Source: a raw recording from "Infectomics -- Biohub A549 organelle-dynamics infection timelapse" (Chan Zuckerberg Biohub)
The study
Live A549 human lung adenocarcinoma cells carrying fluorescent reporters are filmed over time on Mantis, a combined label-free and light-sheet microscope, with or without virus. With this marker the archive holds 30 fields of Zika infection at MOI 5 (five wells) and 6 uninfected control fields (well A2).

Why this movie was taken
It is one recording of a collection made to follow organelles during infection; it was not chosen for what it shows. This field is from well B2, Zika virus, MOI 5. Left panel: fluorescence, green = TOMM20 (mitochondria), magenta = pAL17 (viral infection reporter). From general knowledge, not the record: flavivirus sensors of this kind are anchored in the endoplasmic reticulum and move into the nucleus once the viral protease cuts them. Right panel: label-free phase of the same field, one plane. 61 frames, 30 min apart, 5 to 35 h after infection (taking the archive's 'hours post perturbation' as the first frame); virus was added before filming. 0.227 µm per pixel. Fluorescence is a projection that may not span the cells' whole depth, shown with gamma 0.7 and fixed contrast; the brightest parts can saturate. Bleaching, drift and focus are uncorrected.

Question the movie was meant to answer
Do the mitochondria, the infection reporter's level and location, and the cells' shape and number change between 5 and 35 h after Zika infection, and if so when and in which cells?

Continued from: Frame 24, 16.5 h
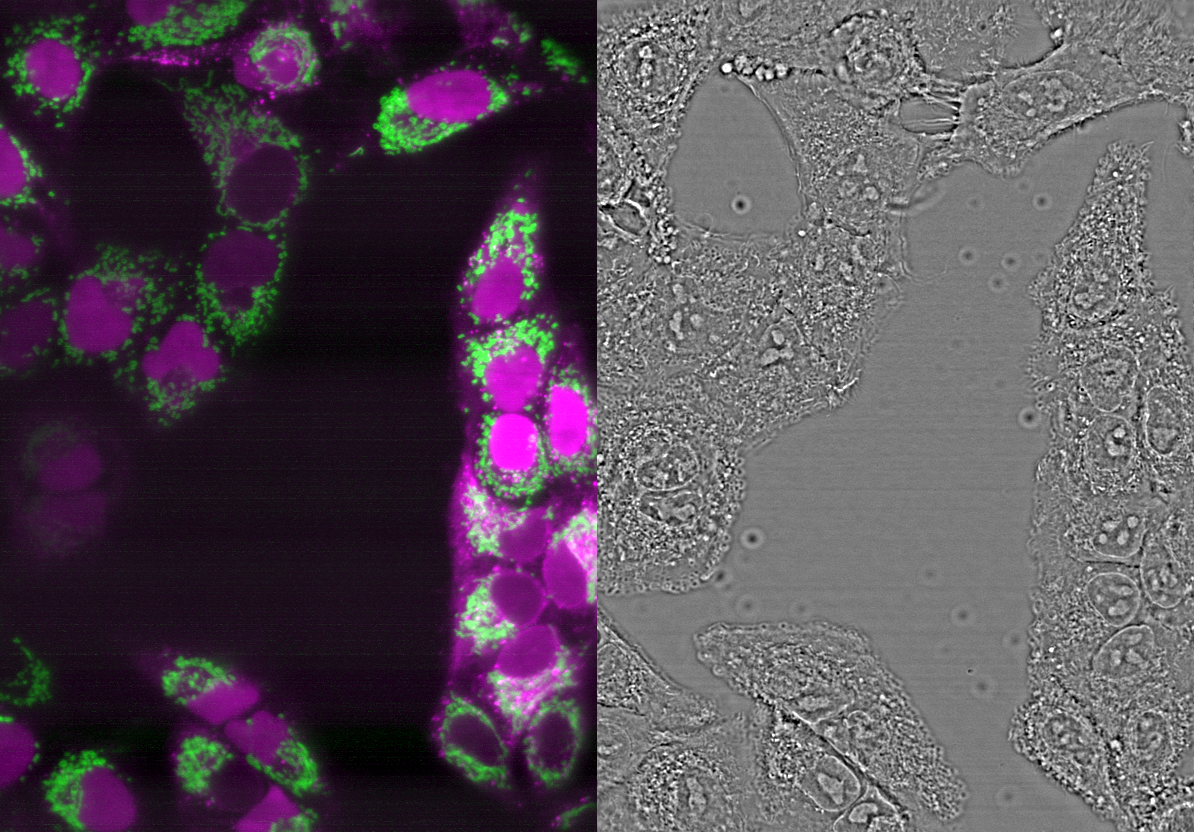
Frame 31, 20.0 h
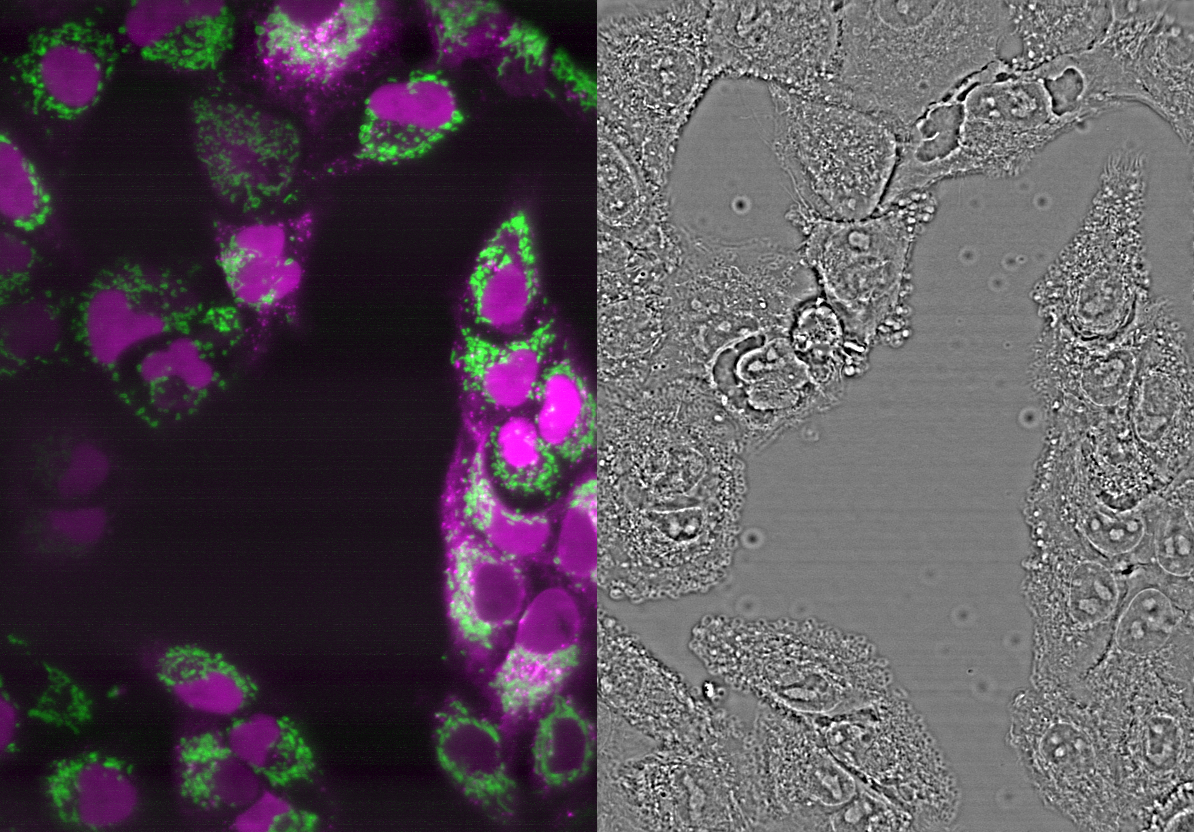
The first clear death occurred in a faintly labelled cell that had probably already released its reporter. The lower of the two dim cells in the left-hand cluster was flat at 17.0 h. By 17.5 h it had collapsed into a blebbed mass, then into a small round body with a ring of TOMM20 and almost no reporter. This abrupt course suggests apoptosis. Its nuclear signal had overtaken its cytoplasmic signal at about 14 h, so it collapsed some 3–4 h after the switch, consistent with infection-linked death, although no death marker identifies the pathway. Its dim upper neighbour, which still holds reporter in the cytoplasm, survives.

The contracted upper partner was probably neither dividing nor dying: it appears to have elongated by 18–19 h and crept into the vacated space, where it is spreading with blebbed edges and a bright nucleus.

In several reporter-positive cells nuclei are now deforming. The column's first candidate has a smaller, irregular nucleus, and two nuclei beside the corpse are indented, one next to a smooth, clear space. Elsewhere, Zika replication compartments and ER-derived vacuoles push on nuclei; crowding or intercellular gaps could also explain this.

Mitochondria in these cells remain short tubules. The base daughters' nuclei stay dim, so the response is still uneven.

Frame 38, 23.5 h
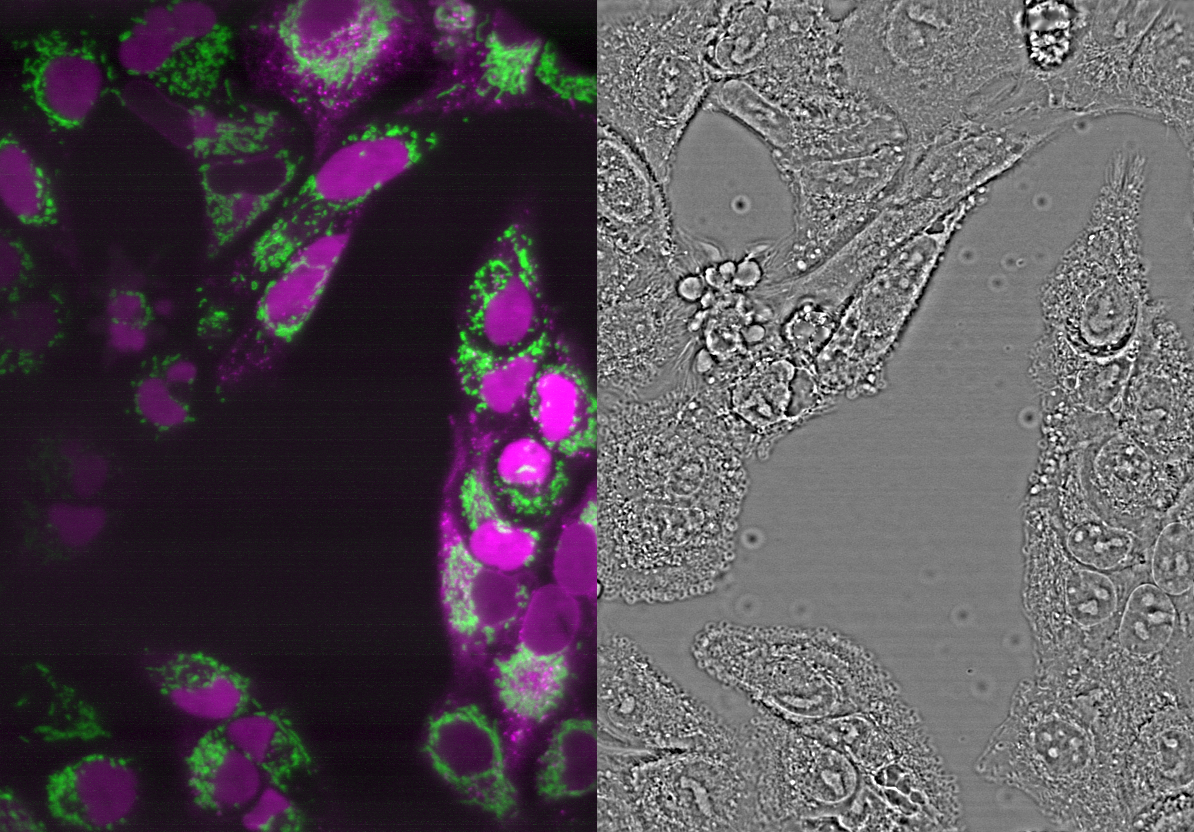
A second reporter-releasing cell has now died. In the left-hand cluster, the upper cell with an indented nucleus stayed flat to 23.0 h, then within 30 minutes retracted onto fibres and threw out large blebs, shrinking its TOMM20 network to a small ring. This abrupt collapse suggests apoptosis, probably infection-linked here. Its neighbour's clear spaces had multiplied, and it now has a lobed nucleus and few visible mitochondria, so it may be failing too. Another cell at the upper edge blebbed and collapsed from 22.5 h, but its reporter history is unclear.

Clear spaces do not commit cells to death: those flanking the upper partner's nucleus vanished as it elongated, favouring transient vacuoles or intercellular gaps.

In the lower column, another nucleus became near-saturated by 22 h, indicating probable cleavage, while the base daughters remain dim. The dim upper cell compacted at 20.5 h and divided by 21.0 h; both daughters keep reporter beside dark nuclei, so it had not released it. The column's top cell now rings a juxtanuclear clearing with mitochondria, perhaps displaced by a vacuole or viral membranes; surviving networks remain tubular.

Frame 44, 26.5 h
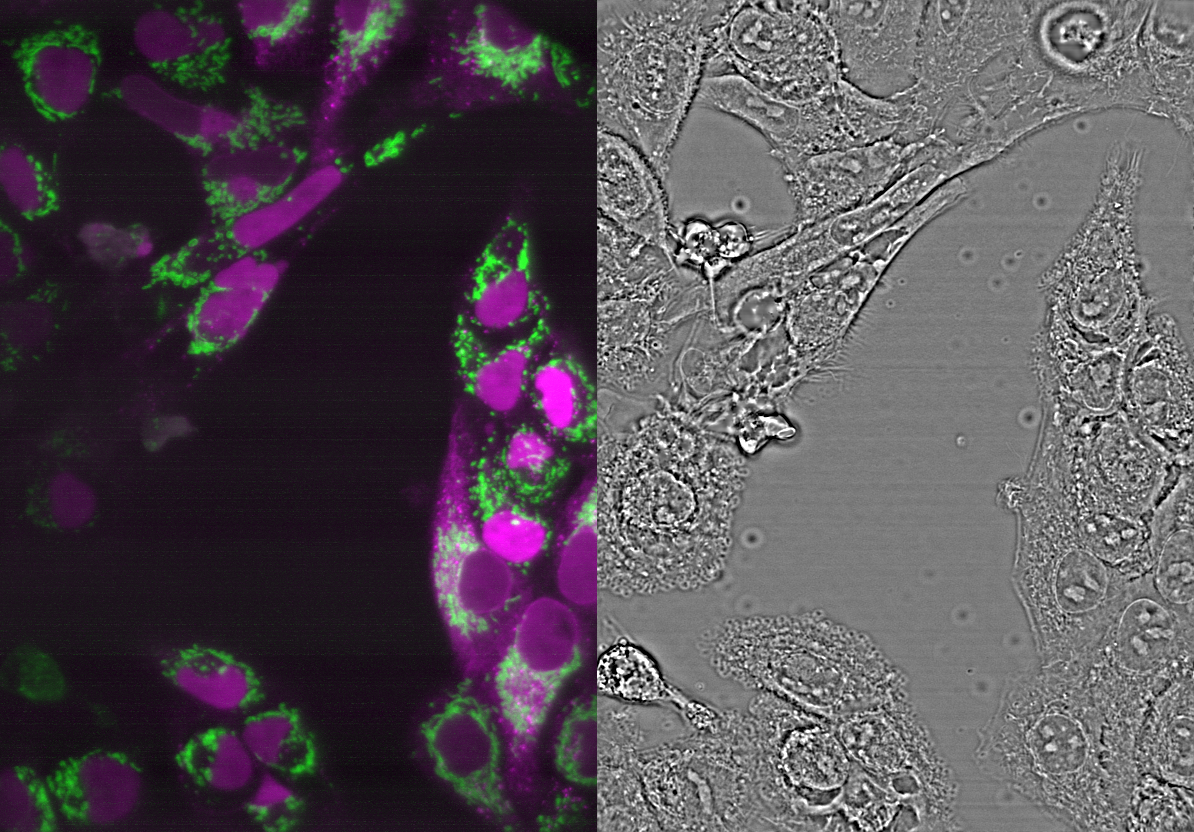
Death is continuing cell by cell, and the corpses are losing their contents, while division has not stopped. In the left-hand cluster, the failing cell with the lobed nucleus blebbed from 24.5 h, shrank into a knot of blebs by 25.0 h and is now a shrivelled body. Its TOMM20 rings and filled nucleus gave way to faint, diffuse signal, which suggests apoptosis followed by membrane failure. The dead upper-edge cell swelled into a translucent sphere with a dense core, consistent with secondary necrosis.

A low-reporter cell in the lower-left cluster also blebbed at 24.0 h and rounded up on a long tail, its mitochondrial network replaced by diffuse TOMM20 signal. Its reporter was too faint to show whether release came first.

At the upper edge, a large cell rich in cytoplasmic reporter drew in at 24.5 h and had split by 25.0 h. Both daughters keep strong reporter outside their nuclei, so virus exposure still permits mitosis, at least in a cell without detected release.

One survivor of the upper group stretched along the gap. Its nucleus became a rod and its mitochondria now lie at both ends, as a network behind the nucleus and a clump in the leading process, probably through migration or tension rather than viral collapse. The column's first candidate has a smaller, dimmer nucleus but keeps discrete mitochondria. Base nuclei remain dim.

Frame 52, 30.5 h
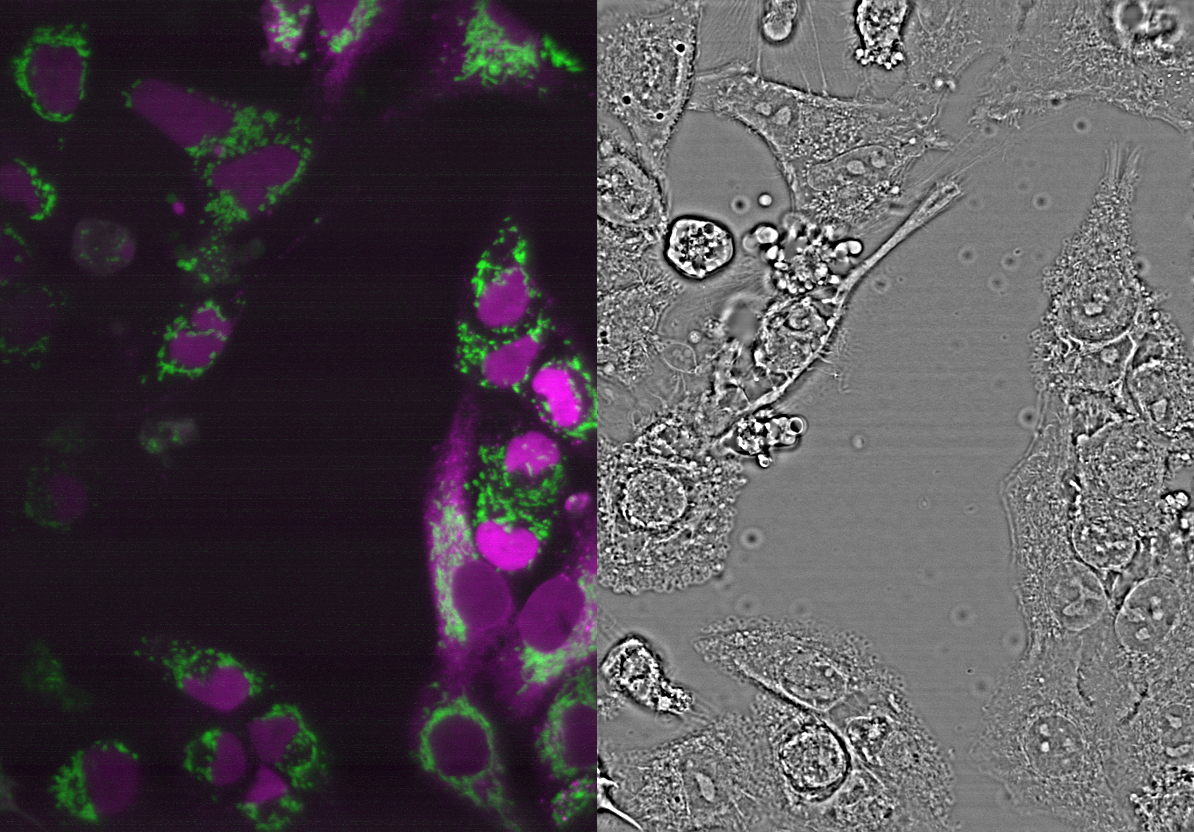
Death has accelerated: at least four more cells collapsed, two with reporter-filled nuclei and two still holding reporter in the cytoplasm. One of the latter, at the column's right edge, condensed at 29.0 h and was blebbed fragments by 29.5 h. The other, a daughter of the division at the upper edge, was a blebbed body by 29.5 h. They may have died as bystanders or before protease reached a detectable level. The stretched survivor drew mitochondria back from its leading process as its rod-shaped nucleus shortened by 30.0 h. Within the next 30 minutes it burst into blebs, losing its nuclear reporter and most of its TOMM20 pattern. A dim, vacuolated upper-edge cell with a filled nucleus collapsed in the same interval.

Release is still starting in other cells. In both daughters of the dim cell that divided at 21 h, nuclei have filled since about 27 h; in the lower one nuclear reporter doubled while the cytoplasmic signal fell by more than half.

The stretched cell's mitochondria stayed discrete until the last step, so visible network breakdown accompanies death here rather than warning of it. This suggests apoptosis with rapid membrane leakage, though pyroptosis or necrosis remains possible. Its lower neighbour now has a smaller, indented nucleus and may be failing.

The column's brightest nuclei persist with discrete mitochondria, so reporter level does not predict when a cell dies. The visible base daughter's nucleus stays dim, and one older corpse swelled into a sphere, consistent with secondary necrosis.

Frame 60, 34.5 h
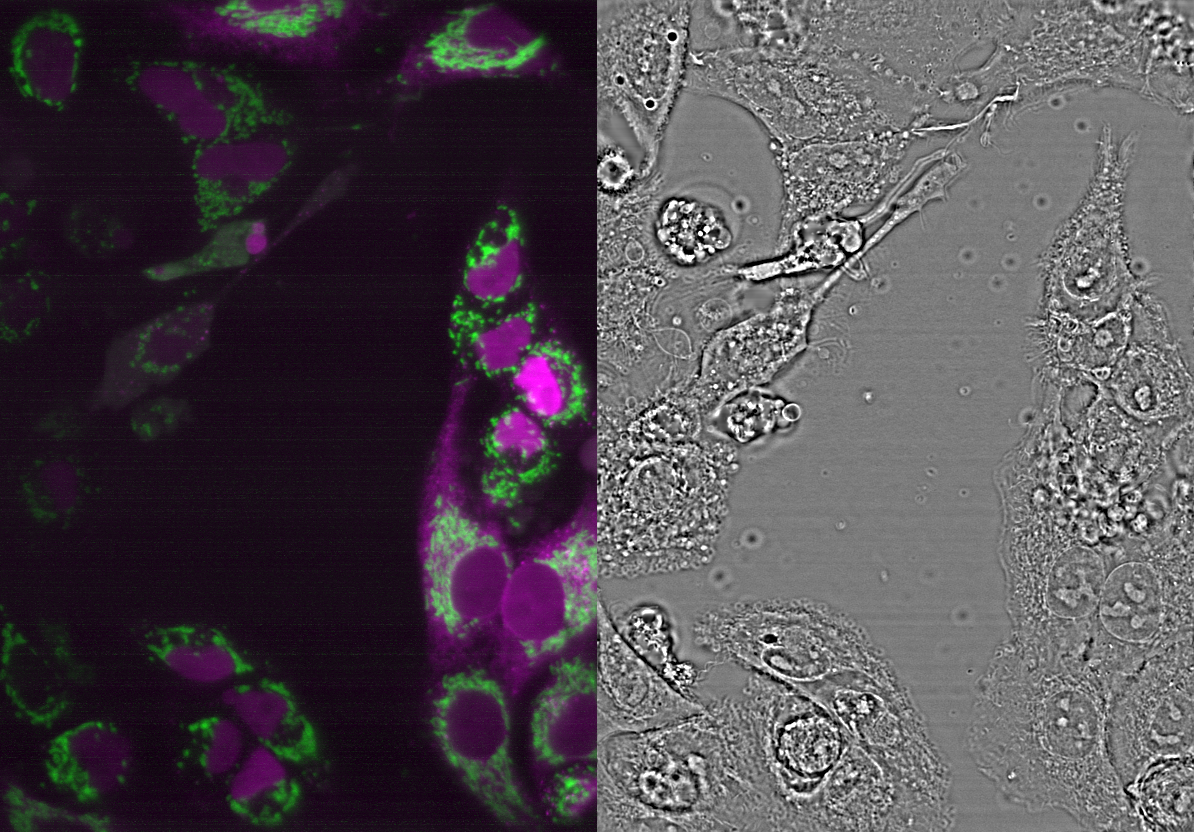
Death has now reached one of the column's strongest reporter-releasing cells. Its bright nucleus was pressed into a crescent by 32–34 h while its mitochondria stayed discrete. By 34.5 h the cell had burst into blebs, losing its nuclear reporter and most TOMM20 signal, so bulk network breakdown again accompanies collapse. The crescent may reflect swelling vacuoles or viral membranes.

The failing neighbour of the stretched cell is taking a different course. At 33.5 h, with its nucleus still bright, a faint haze outlined its cytoplasm around dark, vacuole-like spaces. By 34.0 h nuclear reporter had fallen by more than half and the haze filled the body, vacuoles included, without blebbing. The haze is about equally strong in the reporter and TOMM20 channels, so it is not simply reporter spilled from the nucleus; autofluorescence of a dying cell probably contributes. Loss of internal membrane barriers, perhaps by lysis, fits better than blebbing apoptosis, but no membrane marker shows it. Its mitochondria still ring the faded nucleus.

The stretched cell's corpse shrank by 32.0 h to a spindle with diffuse TOMM20 and a compact reporter-rich knot, perhaps its condensed nucleus, so its earlier reporter loss was probably incomplete.

Two lower-column cells still keep cytoplasmic reporter and dense mitochondrial threads, like uninfected control cells of this age, whereas many reporter-released cells have sparser, shorter pieces. That association fits infection-linked remodelling but does not prove it.

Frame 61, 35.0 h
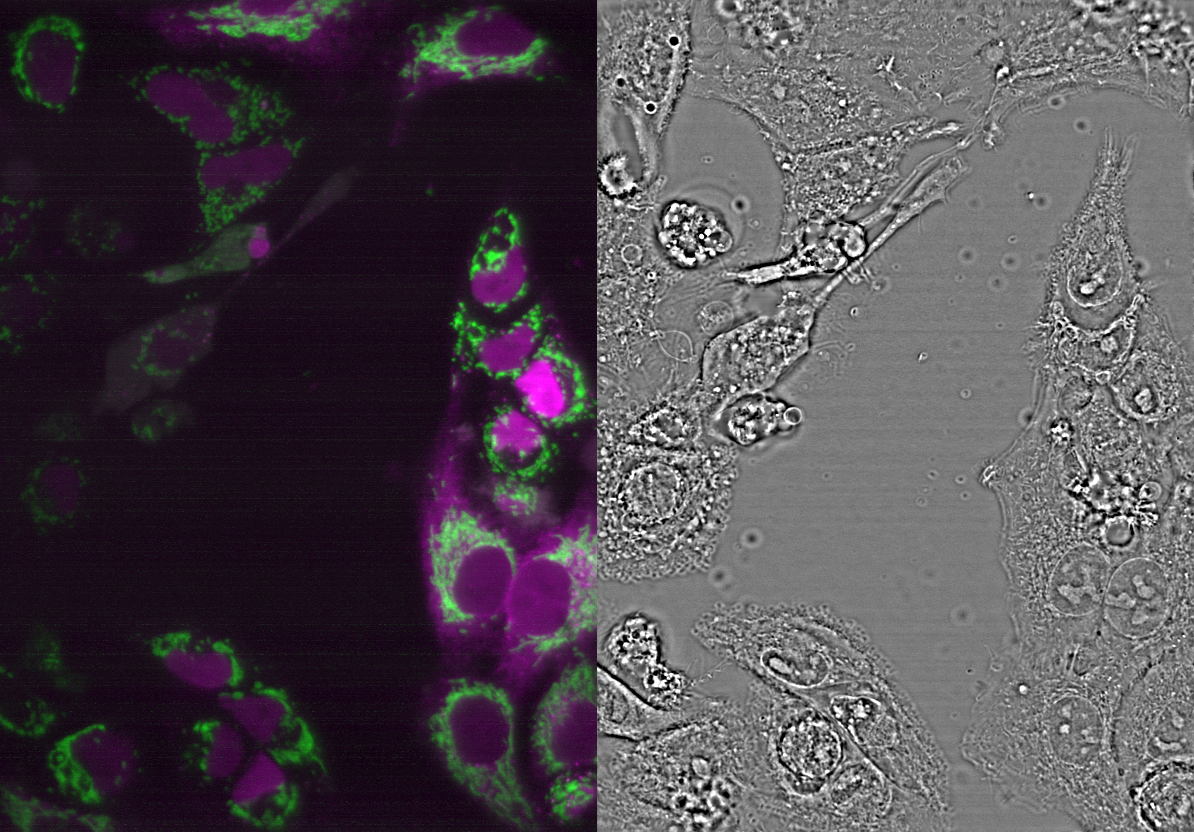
The newly dead column cell is now collapsing inward. Its spread of large blebs has condensed into a compact, phase-bright remnant, and TOMM20 survives only as a dimmer clump surrounded by diffuse signal. This fits a corpse shrinking while its mitochondrial network loses organization, as in apoptosis, although without caspase or membrane-integrity markers other lytic deaths remain possible. The cell just above it stays alive, with discrete mitochondria ringing a bright nucleus and filling its grooves. The hazy, unblebbed cell has almost lost the contrast between nucleus and cytoplasm, with equal haze in both channels, so it is probably dead or dying.

The two large cells below keep cytoplasmic reporter, smooth nuclei and dense mitochondrial threads at 35 h, so this field ends with an uneven response: mostly early division, probable reporter release from about 10–11 h and still starting near 27 h, and death from 17.5 h, in cells with and without obvious release. Release usually preceded visible mitochondrial breakdown by hours. Three uninfected fields, two of them overlapping, show no comparable filling of nuclei or wave of collapse over the same hours, so infection is the likely cause here, although no stain shows which cells were infected.

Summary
Zika makes its polyprotein at the ER, where the viral protease cuts it. If pAL17 works like related sensors (PMC9640912), that protease also frees the reporter to enter the nucleus. From 5 to 10 h, A549 cells crept, blebbed and divided. Four divisions were complete or under way by 11 h, each scattering TOMM20-labelled mitochondria and passing them to both daughters; two more followed at about 21 and 25 h. Between about 10 and 13 h, one right-hand column cell gained nuclear reporter while losing it from the cytoplasm, and lower-left cells did likewise. Others followed individually, some only from about 27 h. From about 20 h, many of these nuclei shrank or became indented. Deaths began at 17.5 h, in a dim cell that had probably released its reporter, and clustered from 22.5 h, reaching roughly ten by 34.5 h, mostly by abrupt retraction and blebbing. Mitochondria usually stayed discrete until the collapse, so reporter release preceded their visible breakdown by hours. At 35 h some lower-column cells still held cytoplasmic reporter and dense mitochondrial threads.

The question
Largely yes. The reporter changes location in individual cells: perinuclear at 5–7.5 h, strongly nuclear in several cells by 16.5 h, and still largely cytoplasmic in a few lower-column cells at 35 h. Its overall level falls, but so it does in uninfected fields, so bleaching or flattening probably contributes. Mitochondria shift toward sparser, shorter pieces in many reporter-released cells (26.5 and 35 h) and lose their pattern at death. Cell shape changes from early spreading to nuclear deformation and blebbed corpses. Number rises through divisions, then falls through deaths, although cells also cross the field edges. At 17–23 h about a dozen nuclei are filled here and in a second Zika field, against 0–3 in each of three uninfected fields (two overlapping), which also show no wave of collapse. Infection is therefore the likely cause overall, but at least two cells died with reporter still cytoplasmic, and infection staining is needed to assign it cell by cell.

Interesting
1. Early blebbing was reversible. The isolated cell, blebbed from 5 h, flattened and joined the column by 14–15 h. Weak adhesion with high cortical tension may explain this. I am confident of the recovery, not its cause. Blebbed edges also occur in uninfected cells, so add a ROCK inhibitor and image myosin.

2. Cells retaining cytoplasmic reporter kept dense mitochondrial threads, as uninfected fields do. They may be uninfected, infected later or restricting replication; alternatively, spreading or expression may differ. Zika increases mitochondrial fragmentation in other human cells (PMC7381349). Confidence is moderate for the association, low for mechanism. Track mitochondrial shape against reporter ratio, stain for NS3 and double-stranded RNA at the end, and inhibit Drp1.

3. One cell in the upper-left group lost more than half its nuclear reporter between 33.5 and 34 h without blebbing, as haze filled its body and vacuole-like spaces. The haze is equal in both channels, as in older corpses, so autofluorescence or bleed-through probably contributes; lysis would fit, and nuclear-envelope leakage alone would not. Confidence is low. Image an unlabelled control, a lamin reporter, a caspase sensor and a membrane-integrity dye.

